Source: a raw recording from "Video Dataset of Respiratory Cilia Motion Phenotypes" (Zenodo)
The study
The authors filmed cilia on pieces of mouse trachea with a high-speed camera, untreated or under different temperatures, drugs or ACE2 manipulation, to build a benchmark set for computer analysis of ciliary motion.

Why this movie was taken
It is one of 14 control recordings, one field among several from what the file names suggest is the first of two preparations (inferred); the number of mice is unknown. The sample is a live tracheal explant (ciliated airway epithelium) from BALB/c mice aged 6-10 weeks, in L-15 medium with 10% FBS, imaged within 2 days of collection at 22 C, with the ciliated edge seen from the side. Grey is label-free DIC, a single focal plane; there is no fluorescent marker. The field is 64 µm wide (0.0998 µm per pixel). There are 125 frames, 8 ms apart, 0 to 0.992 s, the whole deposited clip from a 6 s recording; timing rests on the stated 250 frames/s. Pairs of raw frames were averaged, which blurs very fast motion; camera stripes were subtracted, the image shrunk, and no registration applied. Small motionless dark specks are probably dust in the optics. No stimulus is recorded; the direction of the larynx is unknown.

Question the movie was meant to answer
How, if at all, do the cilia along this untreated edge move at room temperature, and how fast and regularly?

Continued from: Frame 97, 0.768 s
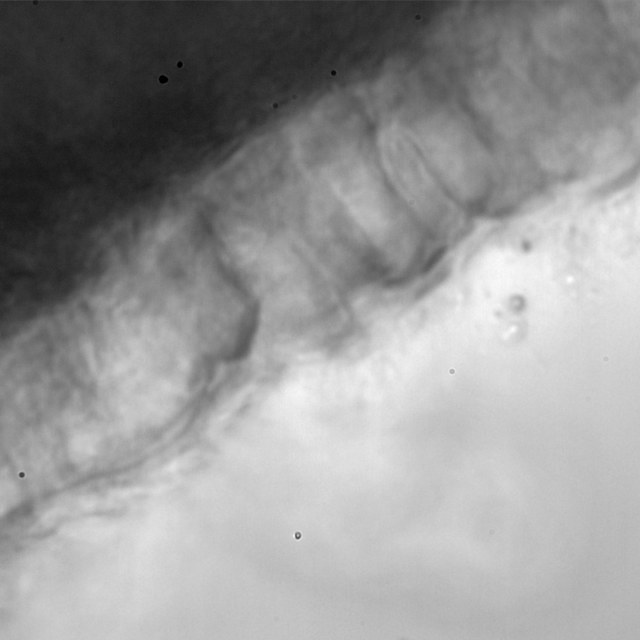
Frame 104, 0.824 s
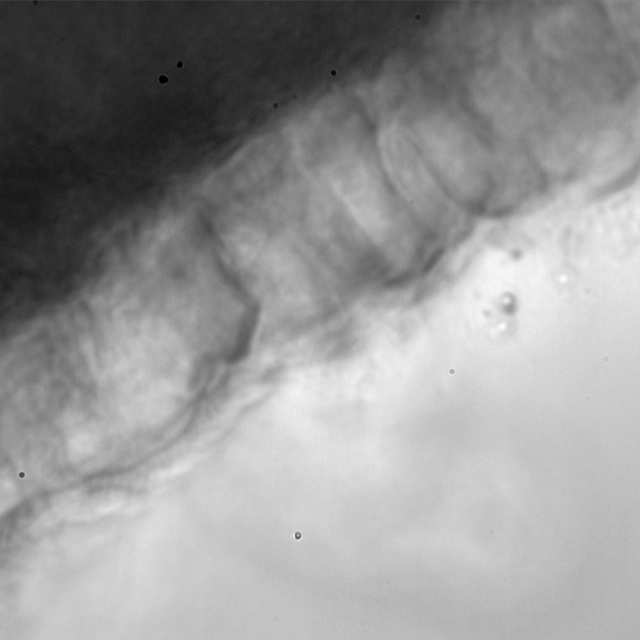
The cilia reach the end of their fifth push and begin a fifth return swing, with backflow on schedule. The particle nearest the epithelium eases back about 0.5 µm by 0.800 s, then moves at a steady 30 µm/s, covering about 1.3 µm toward the large bulging cell in all. The outer particles start slightly earlier and cover about 0.6-1.1 µm, so cilia elsewhere or background flow probably contribute.

On the bulging cell, the scattered outer cilia converge into a long, smooth bundle reaching past the shoulder by about 0.808-0.816 s. Beneath the bundle, a comb of short, evenly spaced strands becomes visible against the apical surface by 0.816 s. These are probably the lower shafts of cilia standing in rows, exposed as the outer parts bend aside or as the array changes depth. Strands again thicken over the neighbouring apex, densest near 0.816 s, and the smooth strand on the next dome's far side begins to loosen. The dome's slower swing is one candidate for the stronger outer backflow.

The neighbouring tuft peaks about 0.18 s after its predecessor near 0.640 s, supporting about 6 Hz with fairly regular timing at that cell. The return may not be finished, and the power stroke remains unassigned.

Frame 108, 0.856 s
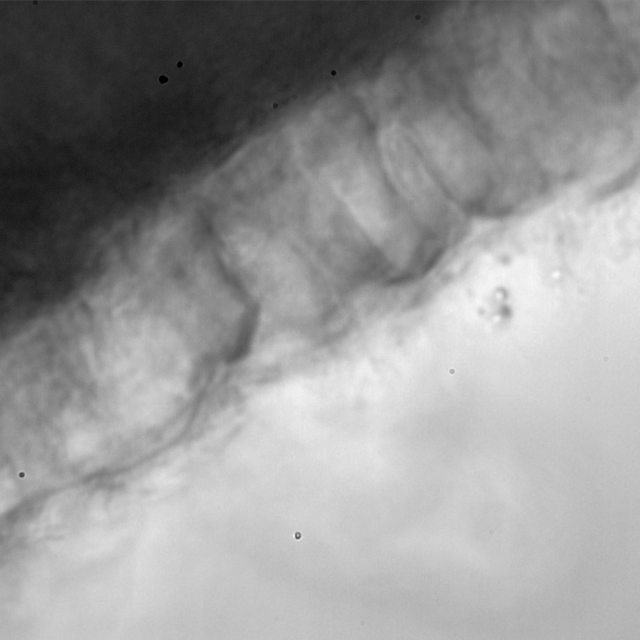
The cilia carry their fifth return swing through, and backflow continues. The particle nearest the epithelium moves another 1.2 µm or so toward the large bulging cell, at a fairly even 40 µm/s. With the earlier part, this return totals about 2.5 µm so far, in line with the others. The outer particles follow by about 0.4-0.8 µm, so the flow still weakens away from the surface.

On the bulging cell, the long bundle past the shoulder holds to about 0.840 s, then frays into fine, divergent strands by 0.856 s, while the comb beneath it breaks into short, irregular tufts. On the neighbouring cell, the haze thins outward and sharper strands appear close to the apex. These cilia are probably leaving the end of their swing slightly out of step, though depth changes could contribute.

The five returns pass their midpoints near 0.15, 0.32, 0.48, 0.66 and 0.84 s, supporting fairly regular flow near 6 Hz here. The outer particles went back farthest in the third and fifth returns, each just as the next dome's gathered cilia loosened. Outer fluid therefore probably adds the dome's slower beat to the faster one nearby. The power stroke remains unassigned.

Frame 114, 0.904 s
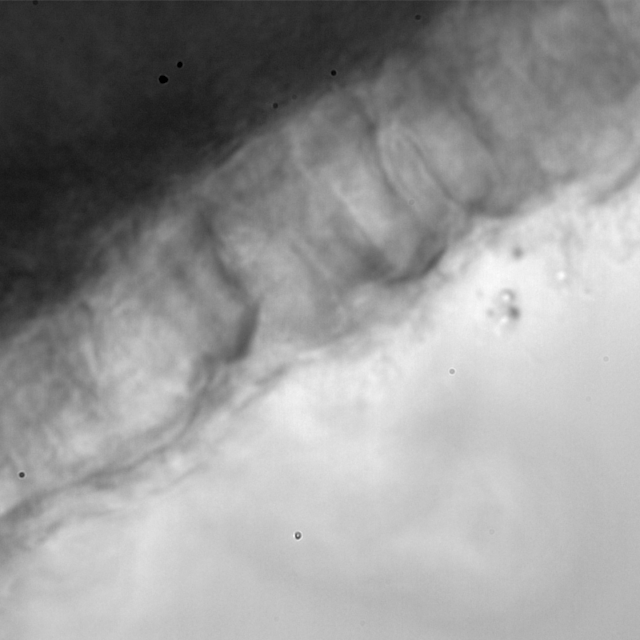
The cilia turn round and drive a sixth push away from the large bulging cell. The particle nearest the epithelium reaches the end of its return at about 0.872 s, then advances roughly 1.7 µm by 0.904 s, peaking near 75 µm/s, close to the fifth push, and is still moving. The outer particles follow by about 0.6-0.9 µm, so this push, like the third, reaches well beyond the cilia, though flow still weakens outward.

On the bulging cell, the frayed strands regroup by about 0.888-0.896 s into a fine outer band, separated from the inner strands by a long bright gap. A distinct bundle also gathers beside the shoulder, while the neighbouring cell's apical outline clears. The wider reach of this push could mean that more cilia, including some outside the focal plane, are swinging together; nothing here counts them.

The flow turned about 0.17 s after its previous turn, and the peak speed comes about 0.18 s after the fifth push's, again near 6 Hz. Each push has been faster than the return before it. That hints that the power stroke points away from the bulging cell, but speed alone does not settle it.

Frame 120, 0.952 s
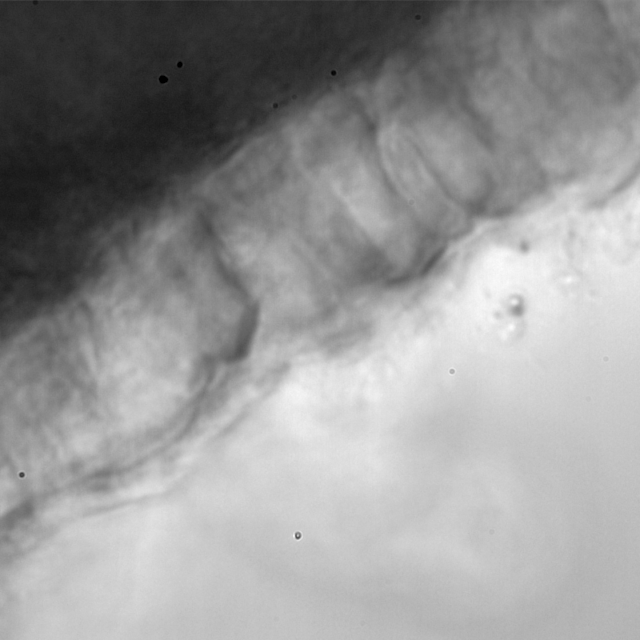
The cilia finish their sixth push and regroup toward another turnaround, with no clear backflow yet. The particle nearest the epithelium advances a further 0.9 µm or so, almost all by 0.928 s, then stalls near 0.936 s. The whole push thus totals about 2.6 µm, within the 2.3-2.7 µm range of the other five, so stroke size near the surface is about as steady as its timing. The outer particles shift about 0.4-0.9 µm, largely away from the surface.

Beside the shoulder of the large bulging cell, cilia gather into a blunt-ended bundle by about 0.936 s, which by 0.952 s runs on into a long outer bundle. Strands thicken into a tuft over the neighbouring apex, and smooth, fine strands sharpen along the next dome's far side. The neighbouring cell is probably near the end of its swing, as at every such turn. The dome reaches this state only about every 0.3 s, so its agreement here is probably a chance meeting of two rates.

This push stops about 0.17 s after the fifth did, again near 6 Hz. The power stroke remains unassigned.

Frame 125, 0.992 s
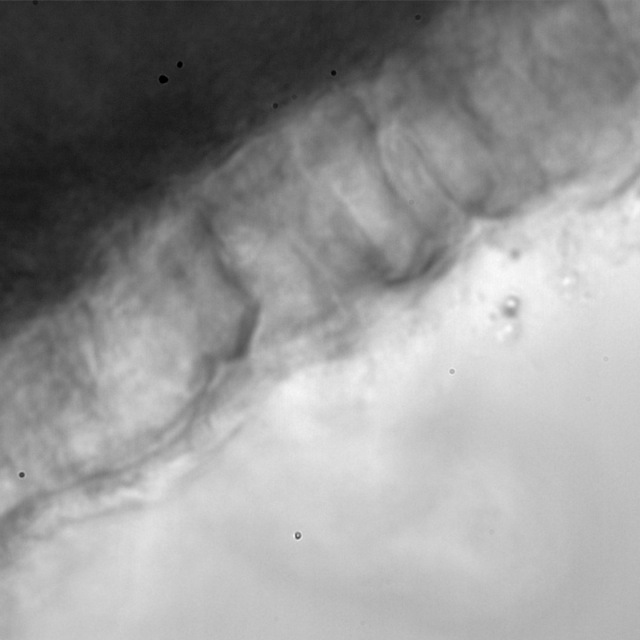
The cilia begin a sixth return swing, and the fluid reverses again as the clip ends. The particle nearest the epithelium starts back just before 0.960 s and travels about 1.1 µm toward the large bulging cell (roughly 30 µm/s). The outer particles follow by only about 0.3-0.7 µm, so backflow again weakens away from the surface.

On the bulging cell, the long outer bundle lifts from the inner strands as a fine, straight line by 0.976-0.984 s, then thins. Short spurs appear beneath it, like the comb near 0.816 s, probably ciliary shafts exposed as their neighbours peel away. Smooth strands along the next dome's far side also spread.

This backflow starts about 0.17 s after the fifth. Six pushes and returns, the last unfinished, therefore support active, regular beating near 6 Hz beside this particle and on the neighbouring cell, with nearly constant stroke size. Over the same second, the bulging cell's shoulder side keeps about 7 Hz, its other side about 4 Hz, and the next dome about 3 Hz, so the edge has no common rate. The power stroke is not established, and one second cannot show longer-term stability.

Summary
Multiciliated cells in this tracheal lining use dynein-driven bending of their cilia to push the fluid above them. From other work, neighbouring cilia coordinate largely through that fluid.

Here the cilia beat throughout, while lateral cell borders and apical outlines hold their places. Cells keep their own time. Strands over the cell next to the large bulging one repeat every 0.17 s, densest near 0.14, 0.30, 0.46, 0.64 and 0.82 s. The bulging cell's shoulder side repeats about every 0.136 s, its other side about every 0.26 s, and the next dome about every 0.3 s.

Near the surface beyond the dome, a particle makes six pushes away from the bulging cell and six returns, the last unfinished. The returns pass their midpoints near 0.15, 0.32, 0.48, 0.66 and 0.84 s. Each full excursion is 2.2-2.8 µm. Fluid farther out usually moves less and more variably.

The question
The movie answers this partly. Cilia on this untreated edge clearly move at room temperature. Locally the beat is regular: near-surface flow cycles last 0.16-0.19 s, about 6 Hz, and the neighbouring cell matches. Along the edge the rate differs, from about 3 to 7 Hz, and each cell's period is similar in both halves of the clip. Two other control fields look similarly patchy. Another group quotes about 20 Hz for wild-type mouse trachea and notes slower beating in colder samples [PMC12566158]. The 8 ms spacing easily resolves these rates, but one second holds only three cycles of the slowest.

Power-stroke direction and stability beyond one second remain unsettled. Pushes peak at 60-80 µm/s and returns at 40-55 µm/s, and the outer particles end farther along in the push direction, which favours a power stroke away from the bulging cell. Yet isolated mouse tracheal cilia can have effective and recovery strokes of similar duration [PMC11312401], so this is only a hint.

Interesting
Cells within about 30 µm beat at different rates, so any appearance of shared phase is brief. In the zebrafish nose, beat frequency is likewise divided into patches, with cilia on one cell beating alike [PMC9940908]. Here the bulging cell seems to hold two rates, perhaps because two cells overlap in depth. Confidence is high for the differences, low for the cause; top-view imaging with cell borders marked would test it.

Near-surface stroke size barely changes, whereas outer particles are carried back farthest in the third and fifth returns. Their motion contains both a 6 Hz and a roughly 3 Hz part, the latter matching the dome. Outer fluid probably sums the strokes of several cells. Confidence is moderate; bead tracking over the full 6 s would test it.

Over the clip the outer particles gain about 2-3 µm along the epithelium, while the nearest returns to within about 0.25 µm of its starting point each cycle. It may be held by mucus or ciliary tips, so it may report cilia more than free fluid. Confidence is low; background drift could also carry the outer ones. Washing off mucus, adding beads and stopping the cilia would separate these.

